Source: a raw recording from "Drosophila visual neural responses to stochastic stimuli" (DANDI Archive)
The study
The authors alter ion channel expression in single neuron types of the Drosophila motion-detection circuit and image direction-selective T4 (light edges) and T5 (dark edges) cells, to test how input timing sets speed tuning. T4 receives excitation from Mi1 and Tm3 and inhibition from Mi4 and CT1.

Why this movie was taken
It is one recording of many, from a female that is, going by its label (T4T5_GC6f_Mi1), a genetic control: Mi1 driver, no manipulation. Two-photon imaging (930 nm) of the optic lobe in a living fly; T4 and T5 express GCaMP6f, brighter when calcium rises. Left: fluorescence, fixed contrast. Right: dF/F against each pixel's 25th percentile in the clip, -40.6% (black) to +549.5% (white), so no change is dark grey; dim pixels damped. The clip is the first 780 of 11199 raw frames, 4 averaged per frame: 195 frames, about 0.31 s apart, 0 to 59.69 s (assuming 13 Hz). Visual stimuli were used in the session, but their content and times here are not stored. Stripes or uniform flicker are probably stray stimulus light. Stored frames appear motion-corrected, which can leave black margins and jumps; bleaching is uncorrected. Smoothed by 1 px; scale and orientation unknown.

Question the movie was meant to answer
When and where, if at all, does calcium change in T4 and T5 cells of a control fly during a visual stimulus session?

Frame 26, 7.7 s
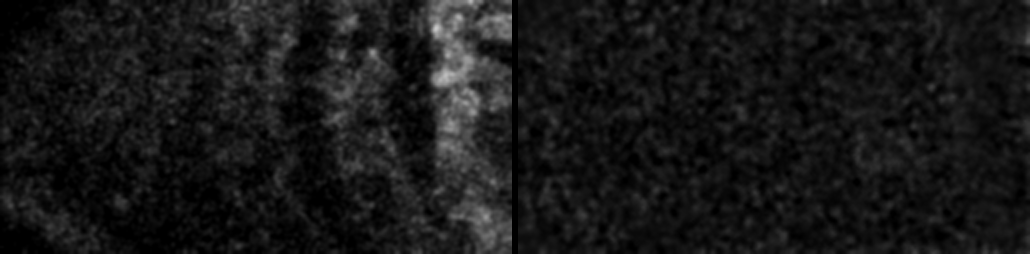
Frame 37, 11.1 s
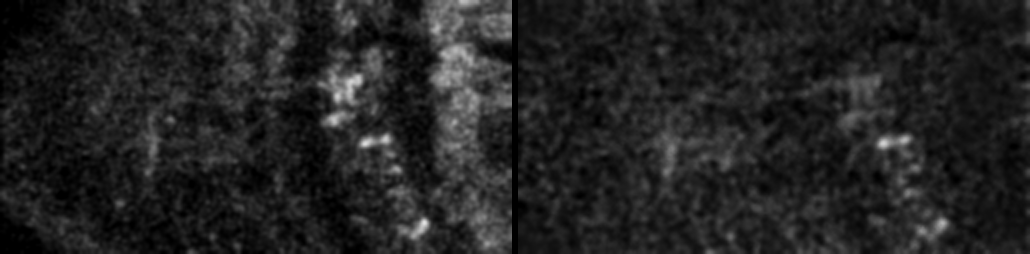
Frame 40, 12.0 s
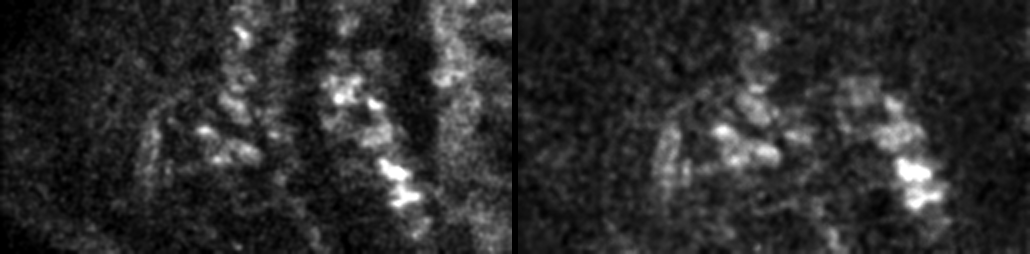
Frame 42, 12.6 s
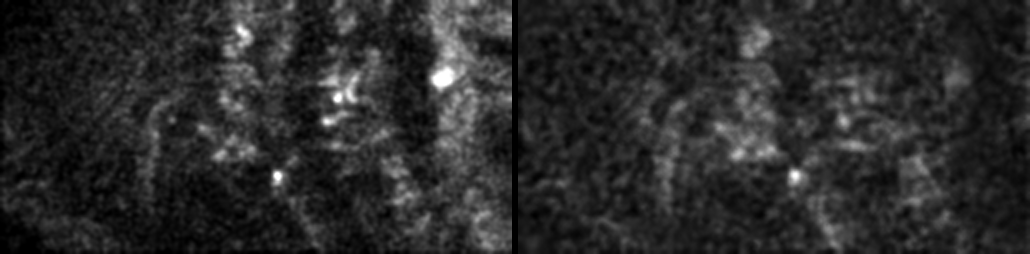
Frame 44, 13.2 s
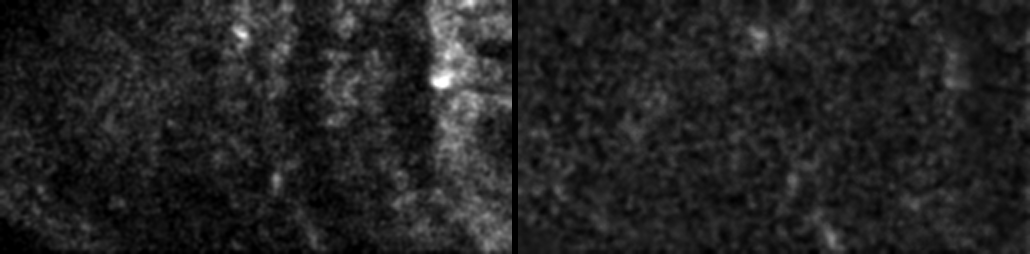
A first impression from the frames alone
Activity runs down the inner band and then back up within one response. Seen: the upper cluster is active at 10.2 s, the row of boutons below it by 11.1 s and the far lower end at 11.4 s. By 11.7-12.0 s the lower end dims while clumps higher up stay bright and a neighbour above them rises. The notes treat 11.4-12.0 s as movement away from the lower end and contrast it with later responses, but the preceding 1.2 s ran toward that end, as at 34 and 59 s. At 34-36 s no return is seen. Inference: a stimulus that reverses, a second edge of opposite direction or contrast, or two intermingled populations (T4 and T5, or two layers) driven in sequence. This weakens the simple claim that whole responses differ in direction.

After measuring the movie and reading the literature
Early patch, then upward activity on one side
In one fly, a response to what looks like a single increase in light began with a weak patch at the top of a band of nerve endings, then activity peaked from bottom to top along one side of the band; the endings did fire in two phases, but nothing indicates that the stimulus itself reversed.

What cannot be tested comes first. The stimulus is not stored, the clip ends before the predicted second return, raw frames are averaged by four, and cell type and layer are not labelled. And one test went against a simple answer: over the whole inner band, this response has no one-way order (rho -0.11, 75 blocks).

T4 cells signal moving light edges and T5 cells dark edges; their terminals form a map of visual space, layered by preferred direction (PMC8769539). The first reader saw activity at 10-12 s run down a band and back up. Two phases are real: 27 of 75 active upper-cluster blocks dip and rise again beyond 2.5 noise units, and 52 of 75 are active in both phases. Along the right flank, peaks then run from the lower end upward (41 blocks, rho -0.73). The left part of the band runs the other way (28 blocks, +0.47). The first, downward part is a set of jumps, and the lower end is already faintly active at its start.

Did the stimulus reverse? Background rises through frames 25-45 in five of six movies; in the sixth, motion and black margins spoil the measure. In this fly no fall exceeds noise. I read this as one light increase, at about 70%. It argues against a dark edge, but would not exclude two light edges moving oppositely, and a related paper says stimulus light was filtered out, so the background may be partly calcium signal.

Other flies help less than I first wrote. One motion-free movie shows a plain upward sweep over its whole field at this time (-0.82); another does so only in its main band (-0.70, whole field -0.24); a third rises by eye in frames with black margins; two are uninformative. None clearly shows the early patch, though two-peaked blocks occur elsewhere too.

The response at 34 s runs down the whole band (96 blocks, +0.89). So the two responses do differ, but the earlier one is not simply its opposite, and here the first reader's caution was fair.

Four-frame averaging could merge fast steps and create jumps in onset; it cannot make two peaks about 1.5-2 s apart. One optical plane can mix layers, and out-of-plane terminals could add apparent order. Excerpting hides the replay.

I favour different terminals responding at different times (about 45%), with the same terminals responding twice close behind (about 35%). What is left as new beyond PMC8769539 is a single-fly sequence, so I score it low.

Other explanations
1. Same terminals respond twice (two-lobed or twice-crossed receptive field, or scattered light then edge): for, 52 of 75 blocks active in both phases; against, map r 0.53. About 35%; not separable at 0.31 s per frame.
2. Stimulus that reverses, or two edges of opposite direction: for, the left part of the band has the opposite order (+0.47) and 15983027 has two bands moving differently; against, background rises without a measurable fall, and 15983115 shows one sweep. About 12%. Two light edges moving in opposite directions would also brighten the screen steadily and are not excluded.
3. Opposite-contrast edge, T4 then T5: only an ON transition at frames 25-45; OFF starts at about frame 68. About 5%.
4. Slow decay of early terminals: against, dip and renewed rise in 27 of 75 blocks and the rise of the block mean. About 5%; it may still hold for some of the other 48 blocks.
5. Drift, focus, saturation: about 3%.
6. Spontaneous activity: about 3%; frame 195 match and shared timing speak against it.

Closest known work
Nearest, PMC8769539 (passages opened): T4/T5 terminals imaged with GCaMP6f during ON and OFF edges; retinotopic tuning maps, layers A and B with two subtypes each. Same: neighbouring terminals of different subtypes have different direction tuning. Left over: the frame-by-frame order of one response with an early patch, not described in the passages I read.
PMC13211874 (passages opened): recordings always start with ON and OFF edges in four directions for ROI selection. Supports the inferred stimulus only.
PMC10522332 (passages opened): T4- and T5-dominant ROIs separated by light versus dark edges. It also says filters keep stimulus light out of the images, which speaks against reading the background as stray light if the same set-up was used here.
PMC5047565 (passages opened): gratings activate direction-specific lobula plate regions.
PMC5582866 (abstract only): T4 ON, T5 OFF, four subtypes each.

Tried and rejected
Clean downward wave: rejected. Single upward sweep of the whole inner band, my first reading: withdrawn, whole band rho -0.11 and left part +0.47. "Same upward sweep in three of five other movies": narrowed, since 15982976 has black margins in 8 of 12 frames and 15983027 depends on the band chosen. My earlier automatic check found no bad frames in any movie; it was faulty, as checks show. Background schedule in all six movies: narrowed to five for ON1. Centroid tracking mixes flanks.
Two-peaked blocks are not unique to this response: OFF1 in the same fly 13 of 83, ON2 5 of 200, OFF2 2 of 93; ON1 in 15983027 16 of 220, 15982935 13 of 127 (motion), 15982422 4 of 40, 15983115 1 of 123, 15982976 0 of 48; ON2 in 15982422 20 of 135.

